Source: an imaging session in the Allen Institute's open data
# Motor cortex as the rewards run out

For 21 minutes, a mouse could earn water only through one neuron near the surface of its motor cortex. It won 12 of the first 34 trials and one of the next 74. That looks like an animal giving up, but the neuron kept bursting at nearly its old rate, and the mouse still licked whenever the water spout came within a step of the goal. The neuron's image was slowly fading, and the machine listening to it registered less and less.

The long run of failures exposed something else. The most active cell in the sample began to answer the tone that opened each trial, as though it were learning the cue. But its answer depended on how the previous trial had ended. It responded strongly when the spout had stayed far away, and not at all when the spout had come close and the mouse had licked it. Two changes that could pass for lost motivation and for learning thus had, at least in part, simpler sources, one in the optics and one in the circuit's dependence on the last few seconds.

## The circuit and the task

The cells lie 125 micrometres deep in primary motor cortex, at about the top of layer 2/3. Pyramidal neurons in this layer are known to fire sparsely, to combine sensory and thalamic input, and to excite one another and the deeper neurons that send commands out of cortex. It is also known that animals can learn to change the firing of a single motor cortex neuron when reward depends on it.

The mouse, a four-month-old female, carried the red calcium indicator jRGECO1a, which in these mouse lines labels mainly excitatory pyramidal neurons (Dana and colleagues, PLoS One, 2018). She had also received an injection apparently aimed at the noradrenaline neurons of the locus coeruleus, but nothing here measures noradrenaline. The records do not say how much training she had had.

The experimenter picked 29 cells, imaged about 19 times a second, and made one the control neuron. On each trial the spout pulled back and a tone sounded a quarter of a second later. Whenever the control neuron's brightness then passed a threshold, the spout stepped toward the mouth about 0.3 seconds afterwards, and the brighter the neuron, the faster the steps came. Fifteen steps, roughly 10 millimetres, within ten seconds won the trial, and a lick released the water. Licks were registered only on contact, which never happened before the twelfth step.

Responses below are percentages of a cell's own resting brightness at the time, and include light from surrounding axons and dendrites. A burst is a brightening more than four times the size of the cell's ordinary fluctuations, and probably reflects several spikes. The median cell burst 1.3 times a minute, and the control neuron 3.7 times. The image jumped in the last two minutes, so the cells' responses come from the first 19. All measurements describe this one session in one mouse.

## The control neuron and its partners

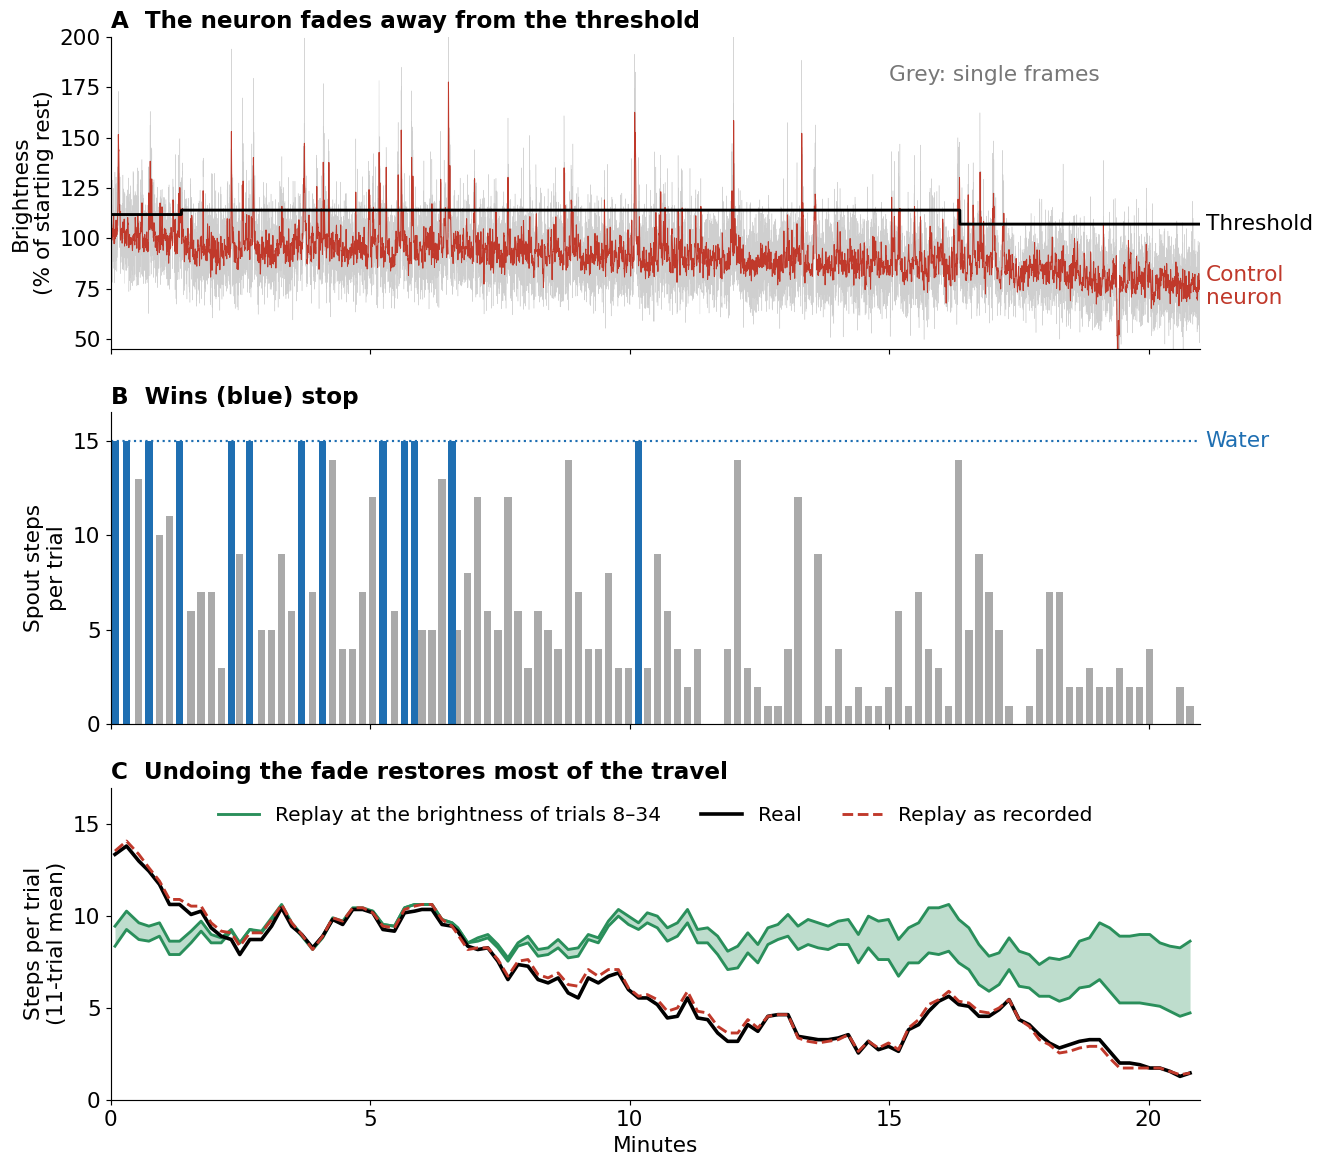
**1. The neuron kept bursting while its signal faded.** Every cell dimmed over the session, by 16 to 30%, and the control neuron lost 25%. The threshold did not follow, and was even raised slightly in the second minute. At first the neuron had to brighten by 12% to move the spout. By the sixteenth minute it needed 35%, about the size of a typical burst at its peak. Two late easings of the settings brought no more wins.

The neuron itself changed much less. It burst 4.3 times a minute during the first 34 trials and 3.4 times a minute afterwards, a difference well within chance. Its mean activity per trial showed no trend.

Replaying its recorded signal through a model of the spout shows what the fading cost. The model matched real travel on trials not used to fit it (correlation 0.97). The spout averaged 9.4 steps in trials 8 to 34 and 4.4 steps thereafter. With the earlier brightness and settings restored, the same late activity would have produced 7.5 to 9.0 steps, depending on how the lost light is put back. Conversely, the first 34 trials, dimmed to the late level, would have yielded one win.

Fading alone could thus have stopped the rewards, but undoing it recovers under half of the lost wins. The restored signal won only 9 to 15% of late trials, against 30% in trials 8 to 34. The largest bursts, the 20 or so above 40%, also fell from 1.8 to 0.6 a minute, a drop at the edge of chance. The neuron may have lost some of its strongest drive as rewards grew scarce. The fading itself was probably optical, since all cells shared it and the field was down to 42% of its starting brightness six minutes after the run. Loss of the water under the lens, or bleaching, are my guesses.

**2. The first two rewards owed little to the neuron, and it showed no lasting learning.** At the start, the threshold sat only about one noise width above rest, so random flicker in single frames moved the spout. In the first seven trials, simulated noise with no bursts at all gave 11.6 steps per trial, against a real 13.4. Only one of the 30 steps in the first two wins fell within a second of a burst. In the next seven wins, about half did.

In the last four wins, 59 of the 60 steps came with bursts. These wins were also fast, taking 1.3 to 3.6 seconds, where the first nine took 5.6 to 9.7. This may have been the start of learning, and the neuron's activity just after the tone was highest around trials 26 to 35. But a run that good appeared in 16% of shuffled trial orders, and once the image had dimmed only a large burst could win anyway.

Reinforcement is thought to work by strengthening whichever inputs were active just before reward. Here the earliest rewards carried little information about the neuron, and its later bursts almost never paid. My guess is that the circuit had too few informative rewards to learn from.

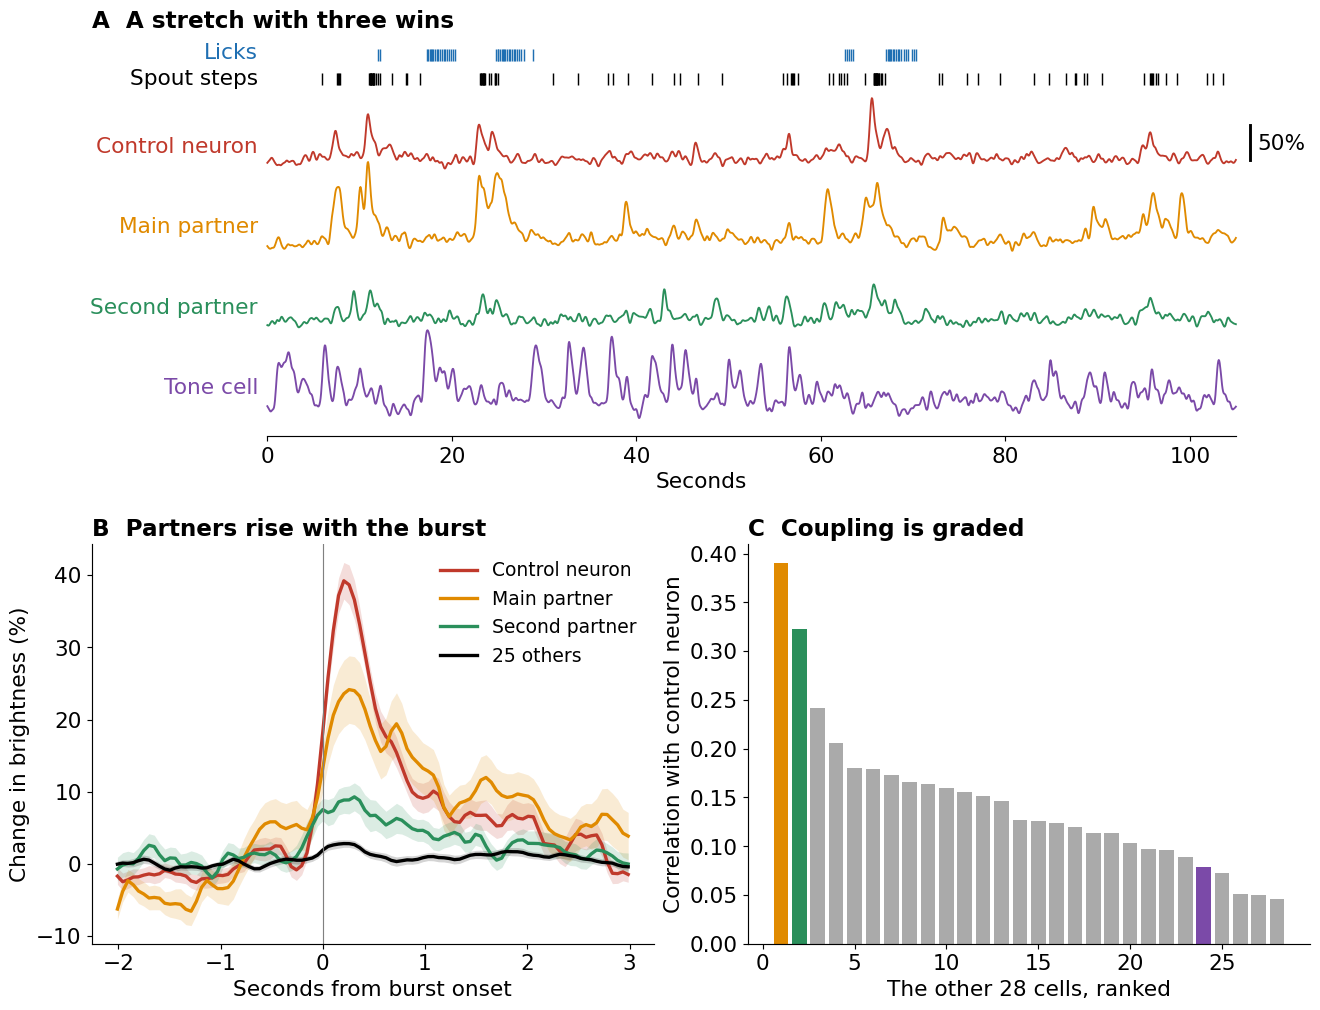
**3. The control neuron burst with two partners.** Most pairs of cells were weakly related, with a median correlation of 0.11. The control neuron and two others formed the three strongest of all 406 pairs, though several other pairs were close behind. It correlated at 0.39 with its main partner and 0.32 with the second, and the partners correlated at 0.38 with each other. The main partner burst within a second of 32 of the control neuron's 70 bursts, where chance would give about 10.

The three rose together, with correlations peaking within one frame of zero delay. That is too early for the partners to be merely reacting to the spout steps that the control neuron caused. Nor were they one cell seen three times: each had bursts of its own, and their frame-to-frame noise was almost unrelated. Slow brain movement accounted for only about 2% of a typical cell's fluctuations.

A looser group surrounded this core. Eleven of the other 28 cells brightened at the onset of the control neuron's bursts, but only about half as many did so reliably away from licks. The control neuron's links to its partners survived setting aside licking, brain movement and the signal common to the field, at 0.26 and 0.16. Even so, the neuron was largely its own: all the other cells together predicted only 19% of its fluctuations in held-out stretches of time.

Shared excitatory input is the likeliest mechanism, perhaps tied to a movement or posture that was not measured. Direct connections could contribute. Rewarding this one neuron therefore meant rewarding a small group. The group did not tighten with practice: the two correlations fell from 0.45 and 0.46 in the first 34 trials to 0.35 and 0.23 afterwards. The early excess came from the moments around licking, and away from those both stayed at about 0.2 to 0.3.

## Around the lick

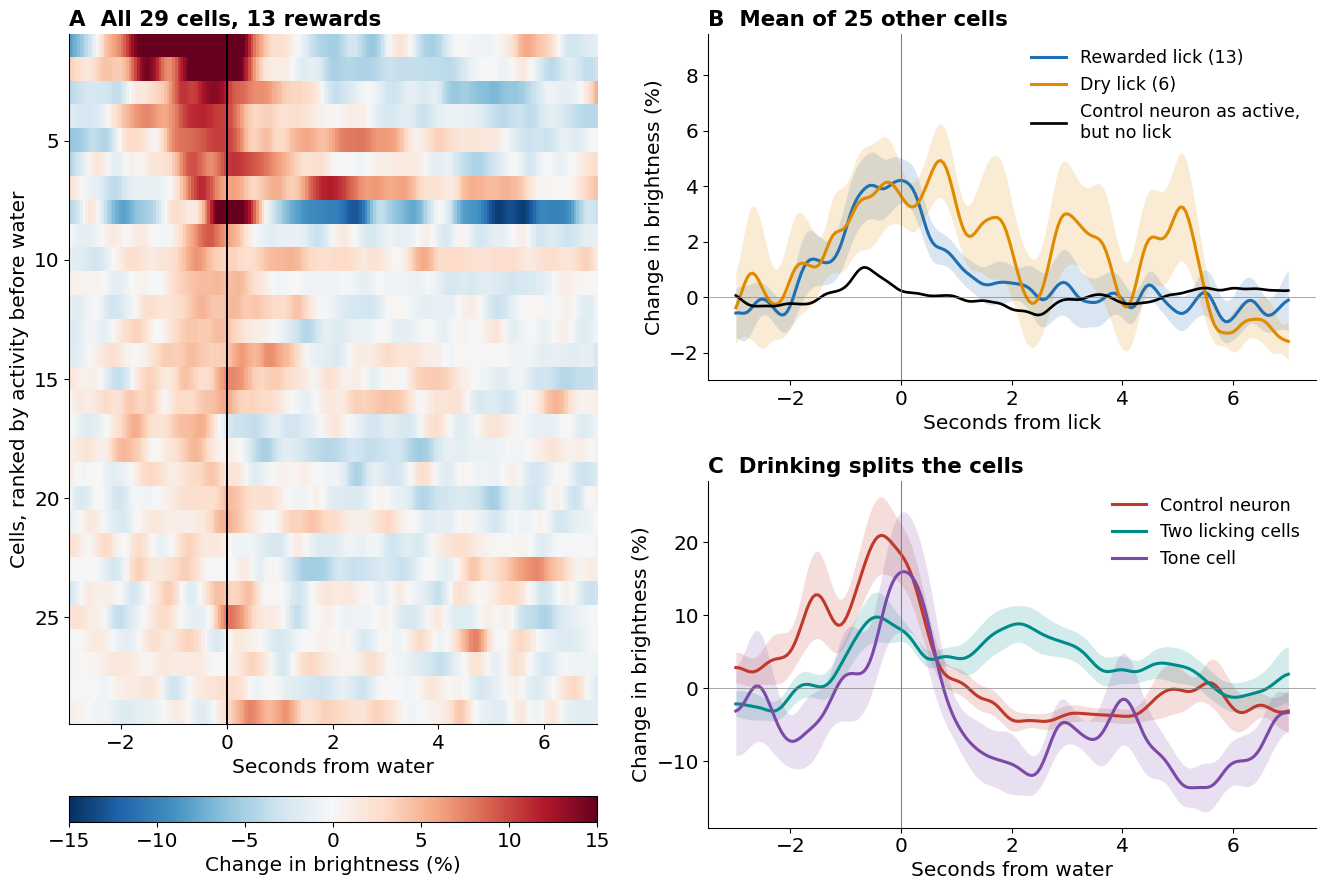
**4. The population surged in the second before the tongue met the spout.** Twelve of the 29 cells were significantly brighter in the second before water, and none was dimmer. The control neuron rose by 18%, as it must if its bursts bring the spout in. But the 25 cells left after setting aside the trio and the tone cell described below also rose, by 4.0% on average. Their rise began about 1.1 seconds before the water and was mostly over 0.6 seconds after it. The eight cells that burst least rose almost as much, by 3.6%, so much of the surge may come from the surrounding mesh of axons and dendrites.

The population was not just following the control neuron. At moments when it was equally active but the tongue never met the spout, the 25 cells rose by only 0.7%. And on six failed trials, the mouse touched a dry spout that had stopped just short of the goal. The same cells rose by 3.7% before those licks, while the control neuron managed an unreliable 5%.

The control neuron, in turn, did not need to burst for the mouse to lick. On two wins she waited nearly five seconds before collecting the water, and the neuron stayed near rest as she did so. Of its 56 separate episodes of bursting, 44 had no recorded lick nearby, but the spout was nearly always out of reach then, and licks at the air would have been missed.

The surge probably reflects input that accompanies noticing the spout and reaching for it. Preparation, arousal and whisker contact cannot be separated here, and the tongue may already have been moving during the rise.

**5. Drinking was quieter than the approach, and it split the cells.** Once water arrived, the mouse licked about six times a second, yet the population fell back almost to its average level. One to three seconds after water, only three cells were significantly raised and three lowered. A cell's activity before the water did not predict its activity during drinking (correlation −0.08).

The two most active drinking cells stayed up by 8% and 6%. They also rose during dry licking, by 18% and 11%, so they probably follow the mouth's movement and not the water. The control neuron settled about 3% below its average, which was not a reliable drop.

The clearest suppression was in the tone cell, so named for the response described next. It fell about 8% below its average during drinking, doing so on 12 of 13 rewards. Apart from a brief recovery as the next trial began, it stayed low until about seven seconds after water. It gave one burst in those periods, where about eight were expected. The brain shifted by nearly a micrometre during drinking, which could explain small changes in brightness but hardly the missing bursts.

The population thus followed the start of licking more than its continuation. A plausible reason is that brainstem circuits, which are known to generate the licking rhythm, need little help from these cells once a bout is under way. This patch of cortex may also simply have little to do with the tongue.

## The start of the next trial

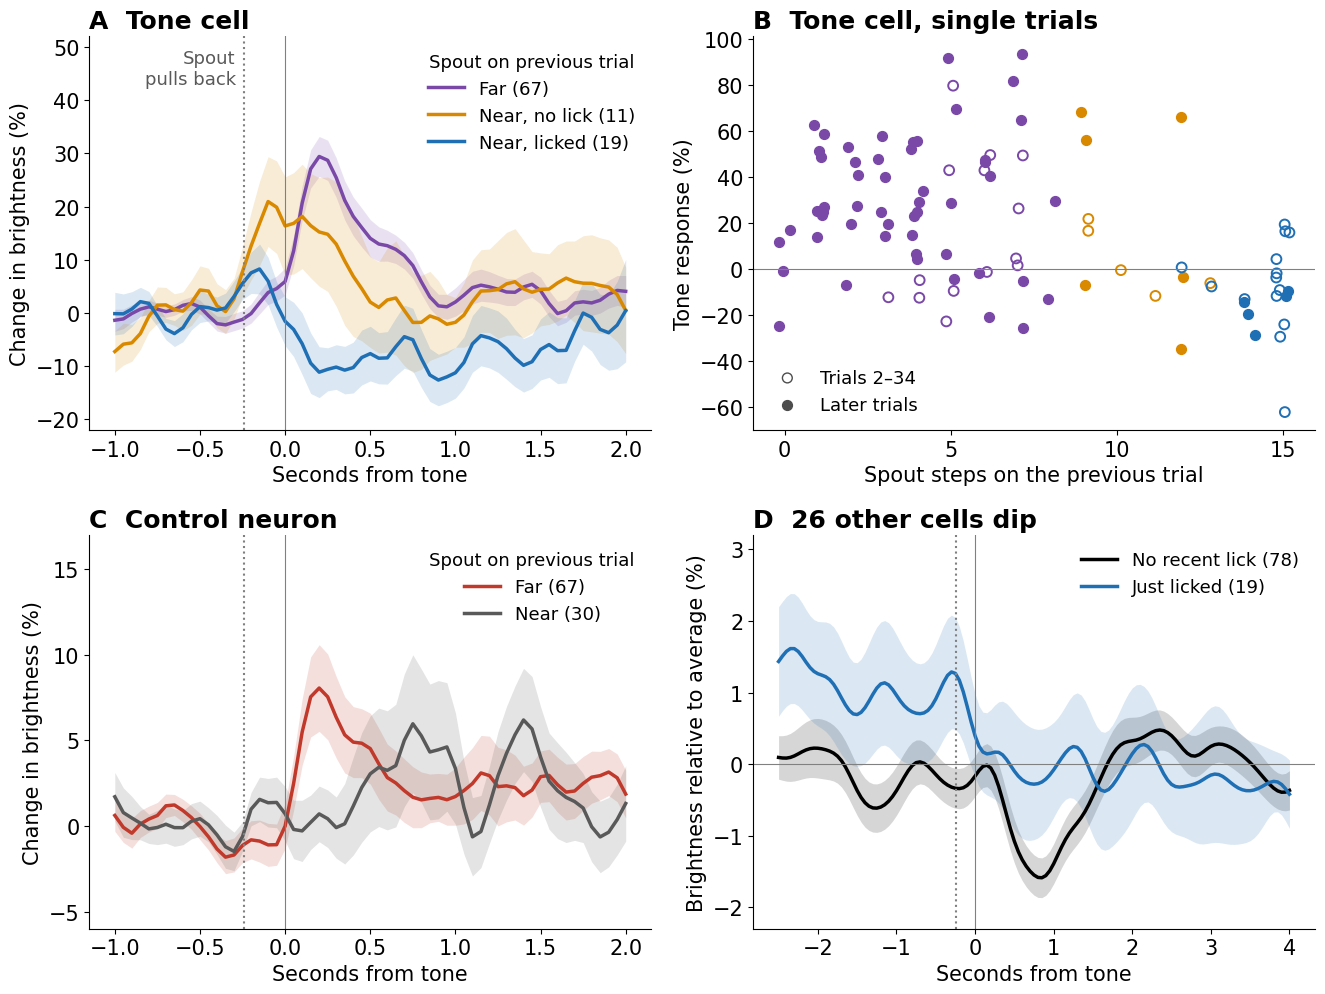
**6. One cell answered the tone, depending on how the last trial had ended.** The tone cell was the busiest of the 29, at 4.9 bursts a minute with many smaller events between, and largely independent of the rest, with a median correlation of 0.04. It was the only cell whose fast response to the tone stood out when all 29 were tested together. The response began about 0.1 seconds after the tone, peaked at 0.2 seconds and was gone by 0.9.

When the spout had made eight steps or fewer on the previous trial, the response was 26% (67 trials). When it had made nine or more, the response averaged zero (30 trials), although the cell started from the same level. The contrast survived comparison with shuffles among neighbouring trials (p = 0.004). On 19 of those near trials, however, the mouse had licked within the last three seconds, and the cell then fell by about 10%, whether or not she had received water. The other 11 gave a variable response averaging 15%. Because she licked only when the spout was nearest, nearness and licking cannot be told apart.

The response averaged 4% up to trial 34 and 25% afterwards, which looks like a cue acquiring meaning. About half of that growth arose because near approaches became rare. The rest appeared among trials of the same kind, from 15% to 29% after far trials and from −4% to about 5% after near ones. This remainder was within chance (p = 0.08), so learning is neither shown nor excluded. The response's size did not predict how far the spout would travel on the new trial.

The control neuron showed a faint copy of the pattern, rising 7% after far trials and not at all after near ones, a borderline difference. Nine of its 70 bursts began within half a second of the tone, against three expected. The start of a trial could therefore reach the neuron that mattered, but apparently least well after the spout had come close.

Two mechanisms fit. A mouse still busy with the spout may be in a state that suppresses the tone cell, as drinking did. Alternatively, a nearby spout has farther to retreat, and its longer withdrawal could mask the tone or tire the pathway that carries it. In favour of this, the cell rose early, during the withdrawal itself, on near trials. One result complicates both accounts: on the four trials with no withdrawal at all, the cell gave no clear response. It may need the withdrawal and the tone together, or be answering the withdrawal alone, which always began a fixed time before the tone.

The response need not be auditory in a strict sense. In mouse visual cortex, much sound-evoked activity is predicted by the small body movements that sounds provoke (Bimbard and colleagues, Nature Neuroscience, 2023). A twitch at the tone could drive this cell too.

**7. The rest of the circuit dipped after the tone.** For most cells, the signal to begin was followed by less activity. Between 0.5 and 1.3 seconds after the tone, 25 of the 29 cells were on average dimmer than before it. Leaving out the tone cell, the control neuron and its main partner, the mean fall was 1.2%. The dip was deepest at 0.9 seconds and had recovered by about 1.8.

The fall was 1.2% after far trials and 1.3% after near ones, and its size was unrelated to the tone cell's response. But a true dip and recovery was clear only on the 78 trials with no recent lick. When the mouse had just been licking, the cells began about 1% above their average and simply settled back to it, as the end of a bout alone might cause.

Brief inhibition, or a withdrawal of background excitation as the mouse becomes alert, would produce such a dip. There is a precedent in whisker motor cortex, where about half of layer 2/3 units reduce their firing as whisking starts and very few increase it (Sreenivasan and colleagues, Neuron, 2016). The dip is small, however. It may belong to the surrounding mesh more than to the cell bodies, and a change in blood volume could contribute.

## What this patch of cortex was doing

These superficial neurons acted mostly on their own, with a few recurring patterns laid on top. A trio burst together, the field brightened broadly as the mouse went for the spout, and a couple of cells stayed on through licking. One busy, independent cell marked the start of a trial, unless the mouse had just been at the spout, while its neighbours briefly quietened.

The control neuron had what learning would seem to require: spontaneous bursts large enough to win, partners that shared them, and a weak input tied to the cue. My guess is that with a threshold that tracked its resting brightness, reward could have built on that input. This session shows the raw material, and a neuron that went on producing it for the nine observed minutes after its last reward.

